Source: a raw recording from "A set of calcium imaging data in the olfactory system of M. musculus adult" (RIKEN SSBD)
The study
The authors use two-photon GCaMP imaging in living adult mice to compare activity during nasal airflow and during odors at several dilutions, in sensory neurons, their axon terminals in glomeruli, and mitral/tufted cells.

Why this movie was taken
It is one trial of a series, not chosen for what it shows, and may be uneventful. The mouse is tracheotomized, with artificial sniffing (one cycle per 0.6 s, about 6 frames; inferred). GCaMP3 reports calcium in olfactory bulb mitral/tufted cells, probably dendrites in glomeruli (inferred). The odor is ethyl hexanoate 1:100 (inferred from the file label) for 12 s; onset near 55 s is inferred, not recorded, so offset would be near 67 s. Both panels show the same 390 x 24 µm strip, about 0.66 µm per displayed pixel. Top: fluorescence, lightly smoothed. Bottom: blurred dF/F against the 48-53 s mean (black no change, red +30%, yellow +80%, white +150% or more, blue -25%, cyan -50%). 284 frames, 0.098 s apart, each the mean of 3 scans, cover 48.0-75.9 s of an 81 s recording. Motion and bleaching are uncorrected; detector offset is not subtracted.

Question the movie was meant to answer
Does fluorescence change around the odor exposure or with the sniff cycle, and if so where, when and in which direction?

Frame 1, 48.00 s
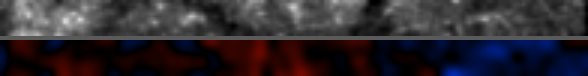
Mitral and tufted cells, the output neurons of the olfactory bulb, each send an apical dendrite into a glomerulus, where its tuft receives glutamate from sensory axons that all express one odorant receptor. Periglomerular and short-axon cells inhibit these tufts and the sensory terminals, so an odor can excite one glomerulus and suppress its neighbour. Some sensory neurons also respond to airflow itself, so in other work bulb activity follows the sniff even in clean air. GCaMP3 reports calcium entering through NMDA receptors and voltage-gated channels; its half-decay of about 0.2 s after short spike trains in cortical neurons [PMC3465963] would blunt a 0.6 s rhythm without erasing it. The trial asks how ethyl hexanoate changes that airflow-driven activity.

The odor is presumably still about 7 s away, so the cells are in their airflow-only state. Grainy, bright neuropil, probably dendritic tufts, is interrupted by darker gaps that may be glomerular borders or vessels. Calcium is not uniform: tufts between the two darkest gaps average about 5% above their baseline mean, while a broad stretch toward the far end, beyond the second gap, averages about 5% below it, with patches near 10%. Neighbouring glomeruli may be at different sniff phases or levels of inhibition, but one frame cannot separate that from noise or slight tissue movement.

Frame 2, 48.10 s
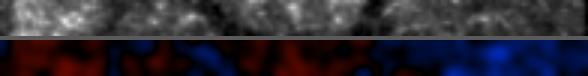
The tufts remain in their airflow-only state, and no large calcium event stands out over this tenth of a second, about one sixth of a sniff. The far-end tufts beyond the second gap sink a little further, from about 5% to 8% below their baseline mean. Photon noise is independent from frame to frame, and averaged over a whole territory it amounts to only about 1%, so noise alone is an unlikely explanation for the low stretch. Its tufts may be in a trough of airflow drive or under periglomerular inhibition, but a slight shift in tissue depth would also last across frames.

The brightest neuropil, at the end away from the low stretch, gains about 3% across its territory, also more than noise should give, so its tufts may be starting a calcium rise. The tufts between the gaps hold most of their modest excess, easing from about 5% to 4%. Small patches that flip within a territory are still probably noise. Testing for a sniff rhythm needs several full cycles.

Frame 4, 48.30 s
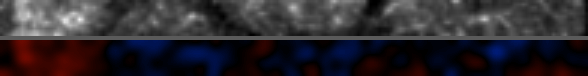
The far-end tufts beyond the second gap climb back to their baseline mean within 0.2 s, about a third of a sniff, from 8% below it to 1% below. So quick a recovery argues against steady periglomerular inhibition. It would fit calcium returning as airflow drives the next volley of glutamate release. The tissue stays within about half a micrometre, so sideways movement cannot explain it, though a small depth shift remains possible.

Other territories do not follow. The tufts between the gaps slip from about 4% above baseline to just below it, and those just before the first gap dip about 3% below. The brightest neuropil rises to about 12% above its mean and then begins to ease. Glomeruli at different sniff phases would produce such opposing changes, and the territory just beyond the second gap, which stays flat, argues against the whole tissue moving; but half a cycle cannot show a rhythm.

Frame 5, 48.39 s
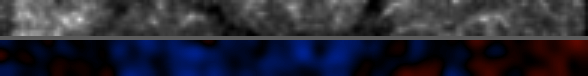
The far-end tufts beyond the second gap keep gaining calcium, moving from about 8% below their baseline mean through it to 3% above, all within about 0.3 s, or half a sniff. A steady climb on that timescale is what an airflow-driven volley of glutamate would give, but this is still only one rise.

The brightest neuropil does the opposite, falling over 0.2 s from about 12% above baseline to just below it. In cortical neurons GCaMP3 loses half its signal in about 0.2 s [PMC3465963], so a fall this quick is close to what the indicator allows if airflow-driven glutamate release has paused. The tufts from there to the second gap now sit about 6-7% below baseline, again together. Periglomerular inhibition could lower several glomeruli at once, but a shared trough between sniffs is simpler. The tissue shifts by well under a micrometre, too little sideways movement for changes of this size; a small depth change is not excluded, although the territory just beyond the second gap does not change.

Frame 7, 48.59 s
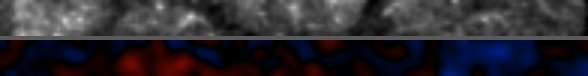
The tufts just before the first gap take up calcium, rising from about 7% below their baseline mean to 5% above it on average, mostly in the last 0.1 s, with stronger patches in the lower part of the territory. An airflow-driven glutamate volley could open enough NMDA receptors and calcium channels for such a rise. Any sideways shift is well under a micrometre and moves this territory's mean by a fraction of a percent, so a calcium rise is the better reading, although a depth change cannot be ruled out.

The far-end tufts reverse, falling from about 3% above baseline to 4% below within 0.2 s. They are low again about 0.6 s after the first frame, one inferred sniff, which fits my reading of their climb as an airflow volley, but a single return cannot establish a rhythm. The brightest neuropil passes through a low of about 6% below baseline and turns up again, and the tufts between the gaps return near baseline, which argues against sustained periglomerular inhibition. The far end falls as these territories rise, as glomeruli at opposite sniff phases would.

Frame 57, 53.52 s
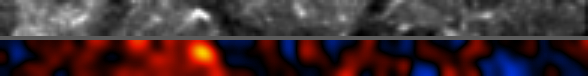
The tufts follow the artificial sniff through clean air. Between 48.6 and 53.5 s the brightest neuropil rises and falls about once every 0.60 s by some 10-15% from trough to peak, the tufts between the gaps by about 10%, and the far-end tufts by about 9%, peaking roughly a third of a cycle after the brightest neuropil. The territory just beyond the second gap stays flat within a few percent, so neither tissue movement nor a shared brightness change can drive the rhythm. Airflow-sensitive sensory neurons probably release glutamate in some glomeruli and hardly at all in that one.

The tufts just before the first gap follow less regularly, with stronger bursts near 49.3 and 51.7 s and little response between. At 53.52 s they peak at about 19% above baseline, the largest rise before the inferred odor onset, with their curved process, perhaps a dendrite, going from about 30% to 75% within 0.2 s. The brightest neuropil and the tufts between the gaps rise in the same sniff while the far end dips.

The tissue also drifts by about 3 µm along the strip from 52.3 s. That accounts for small gains beside losses along fine structures and inflates the process, but the territory was still near baseline after most of the drift had occurred.

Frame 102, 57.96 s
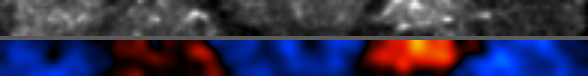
The odor recruits one glomerulus strongly and changes its neighbours in different ways. Tufts just beyond the second gap switch on at about 55.2 s, reach 30% above baseline within two or three frames and about 60% by 56.6 s, then fall from 48% to 30% by 57.96 s. Calcium now follows the sniff where airflow alone gave no detectable rhythm, as expected if odor-activated sensory axons release a glutamate volley each cycle.

The brightest neuropil responds too, but briefly: it peaks at 29%, 45% and 26% above baseline on the first three odor sniffs, then sinks to about 12% below. The far-end tufts rise by about 15% on the first two sniffs, then drop to nearly 20% below baseline by 57.3 s and almost lose their sniff ripple. Lateral inhibition recruited by the strong early volleys could produce these reversals, but weaker sensory input could as well; in other work suppressed calcium in these cells nearly always came with reduced glutamate input [PMC8059884]. The tufts between the gaps fall about 10% from the first sniffs, with a shallower ripple.

The tufts before the first gap swing from near baseline to about 20% above on each sniff. The tissue stays nearly still in this period, so a shift cannot explain these changes.

Territories beyond the second gap therefore respond separately.

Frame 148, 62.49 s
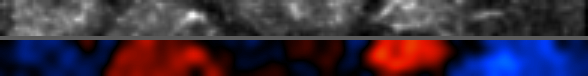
The odor-activated glomerulus just beyond the second gap remains engaged about 7.5 s after inferred onset, but its mean response has sagged from roughly 25-45% above baseline near 58-59 s to 11-25%, and its hot spot has weakened. Sensory adaptation or presynaptic inhibition could weaken glutamate release, although the tissue shifted by about 2 µm near 59.5-60 s, so a change of depth may contribute.

The tufts before the first gap carry the sniff most strongly: their swings have about doubled from the airflow-only period to some 20% from trough to peak. In the latest cycle they fall from 23% above baseline to 4% over 0.4 s and recover most of it in 0.2 s, as expected of a volley read through GCaMP3. The active glomerulus turns up one frame earlier here, but over the odor period the two rise together, so this is not a lasting phase difference.

The far-end tufts stay about 16-22% below baseline and their sniff ripple shrinks to about a third of its clean-air size, so the odor removes airflow-driven activity there. The brightest neuropil also stays low, averaging 13% below and peaking still short of baseline. Only the tufts between the gaps return to swinging around it, abruptly at the time of the tissue shift.

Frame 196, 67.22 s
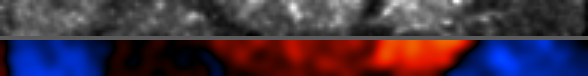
The odor-activated glomerulus just beyond the second gap is driven harder late in the odor than at 62.49 s. Its mean climbs from about 65 s to a peak of 76% above baseline at 66.24 s, then falls from 67% to 31% between 66.73 and 67.22 s, keeping its sharp far border. The recovery argues against a purely progressive sensory adaptation; presynaptic inhibition, odor delivery or a slow depth shift may have varied. Other trials of this field show the early sag but not this late surge. The fall is already longer and deeper than the sniff troughs just before it, so odor-driven release is probably ending, although one cycle cannot prove it.

The tufts before the first gap fall with it, from 17% above baseline to near it, after their largest swing of the trial, 42% at 63.2 s. The brightest neuropil had recovered to swing around baseline from about 63 s, but now drops from 7% above to 16% below and keeps falling. The tufts between the gaps dip, then rise to 14% while the others stay low, so their airflow drive continues where the others lose theirs. The far-end tufts stay about 15% below baseline throughout, so their suppression, from lateral inhibition or reduced sensory input, outlasts individual sniffs.

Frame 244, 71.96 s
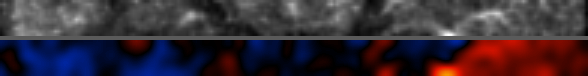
The odor-activated glomerulus loses its drive: its tufts fall to near baseline by about 67.9 s and stay within a few percent of it, again without a sniff ripple. Sensory terminals have probably stopped releasing odor-evoked glutamate, letting calcium clear.

The neighbours show strong off-responses. The far-end tufts climb from about 16% below baseline near 67.5 s through it at about 69 s to 15-20% above by 71 s, with their sniff ripple restored. The rise takes about 3 s and passes smoothly through a 1 µm tissue jump at 68.3 s; the same slow reversal follows the odor in other trials of this field, so a chance depth shift is unlikely. Release from inhibition or an after-effect in the sensory neurons could produce it. The arching process and a hot spot near the border stand out as these tufts brighten.

The brightest neuropil does the reverse: it sinks to about 25% below baseline at 68.4 s, almost without ripple, then recovers slowly to 9% below. Lingering inhibition or weakened sensory input fits this better than bleaching, which would not recover. The tufts between the gaps swing vigorously, up to 17% above baseline at 68.5 s. Those before the first gap average about 5% below, with swings a third of their odor-period size.

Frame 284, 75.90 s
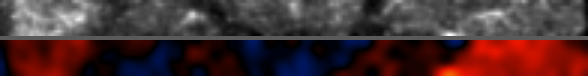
By about 9 s after inferred odor offset, the mitral and tufted cells are back under airflow drive, though not every glomerulus is back at baseline. The brightest neuropil has crossed its baseline at about 72.2 s and again swings by some 14% on each sniff, its size before the odor, around a mean that ends near 10% above. Its earlier deficit was therefore a reversible suppression, not bleaching. The tufts between the gaps swing by about 12%. Those before the first gap swing by only about 7% around baseline, apart from one rise to 10% near 72.7 s, so their large odor-period swings have not returned.

The far-end tufts remain about 8-27% above baseline, with the same arching process and bright spot, and their sniff ripple is back at its airflow-only size. They still peak more than a third of a cycle after the brightest neuropil, much as before the odor, which fits a fixed sniff phase for each glomerulus rather than rocking tissue. An excess this long outlasts a brief rebound, so a slow post-odor response is more likely; the tissue position is steady. The odor-activated glomerulus stays within a few percent of baseline, without a clear ripple, supporting a response confined to the odor period.

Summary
Mitral and tufted cells receive glutamate from sensory axons in glomeruli, while local interneurons inhibit both partners. Before the odor, airflow drove most territories at one cycle per 0.60 s, by about 9-15% from trough to peak, each with its own phase; the glomerulus just beyond the second gap stayed flat. At about 55.2 s that glomerulus switched on, reached 60% above baseline by 56.6 s, sagged to 11-25% near 62 s, surged to 76% at 66.2 s and was back near baseline by 67.9 s. The brightest neuropil rose by up to 45% for three sniffs, then fell below baseline. The far-end tufts rose for two sniffs, then stayed 15-20% below and nearly lost their sniff ripple. The tufts before the first gap doubled their sniff swings. After the odor, the brightest neuropil sank to 25% below before recovering above baseline, while the far-end tufts climbed over about 3 s to 15-20% above and stayed raised.

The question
Yes to both parts. Fluorescence changes with the odor in every territory, in different directions: a rise in the glomerulus beyond the second gap, a brief rise then suppression in the brightest neuropil and the far end, larger swings before the first gap, and a modest early fall between the gaps. The main odor responses recur with similar timing in three other trials of this field, so chance drift is not their cause. The sniff rhythm is clear before, during and after the odor. Tissue drifted by up to about 3 µm, but sideways drift changes territory means by only a few percent at most, and movement would not spare one glomerulus. Odor timing is inferred, no sniff trace is recorded and no blank trial was compared, so an effect of odor-flow switching is not excluded.

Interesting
1. In the far-end tufts the odor lowers calcium and cuts the airflow ripple to about a third, after two sniffs of excitation. Lateral inhibition could build up, or sensory input could fall; in other work suppressed calcium in these cells nearly always came with reduced glutamate input [PMC8059884]. High confidence in the event, low in the mechanism. Test: image sensory terminals or glutamate with tuft calcium, with and without GABA-B blockade.

2. Two territories show opposite after-effects, a slow rise at the far end and a deep, recovering dip in the brightest neuropil. High confidence in the events, because they repeat across trials. Lingering inhibition or sensory after-effects could cause them. Test: vary odor duration and dilution, and stop the airflow at odor offset.

3. The odor-activated glomerulus shows no detectable airflow rhythm yet follows the sniff during odor. Its sensory neurons may lack airflow sensitivity, or their clean-air input may be too weak to reach the tufts. Its late surge is absent from the other trials, so low confidence that it is a fixed feature. Test: image its sensory terminals across airflow speeds, with an odor monitor.

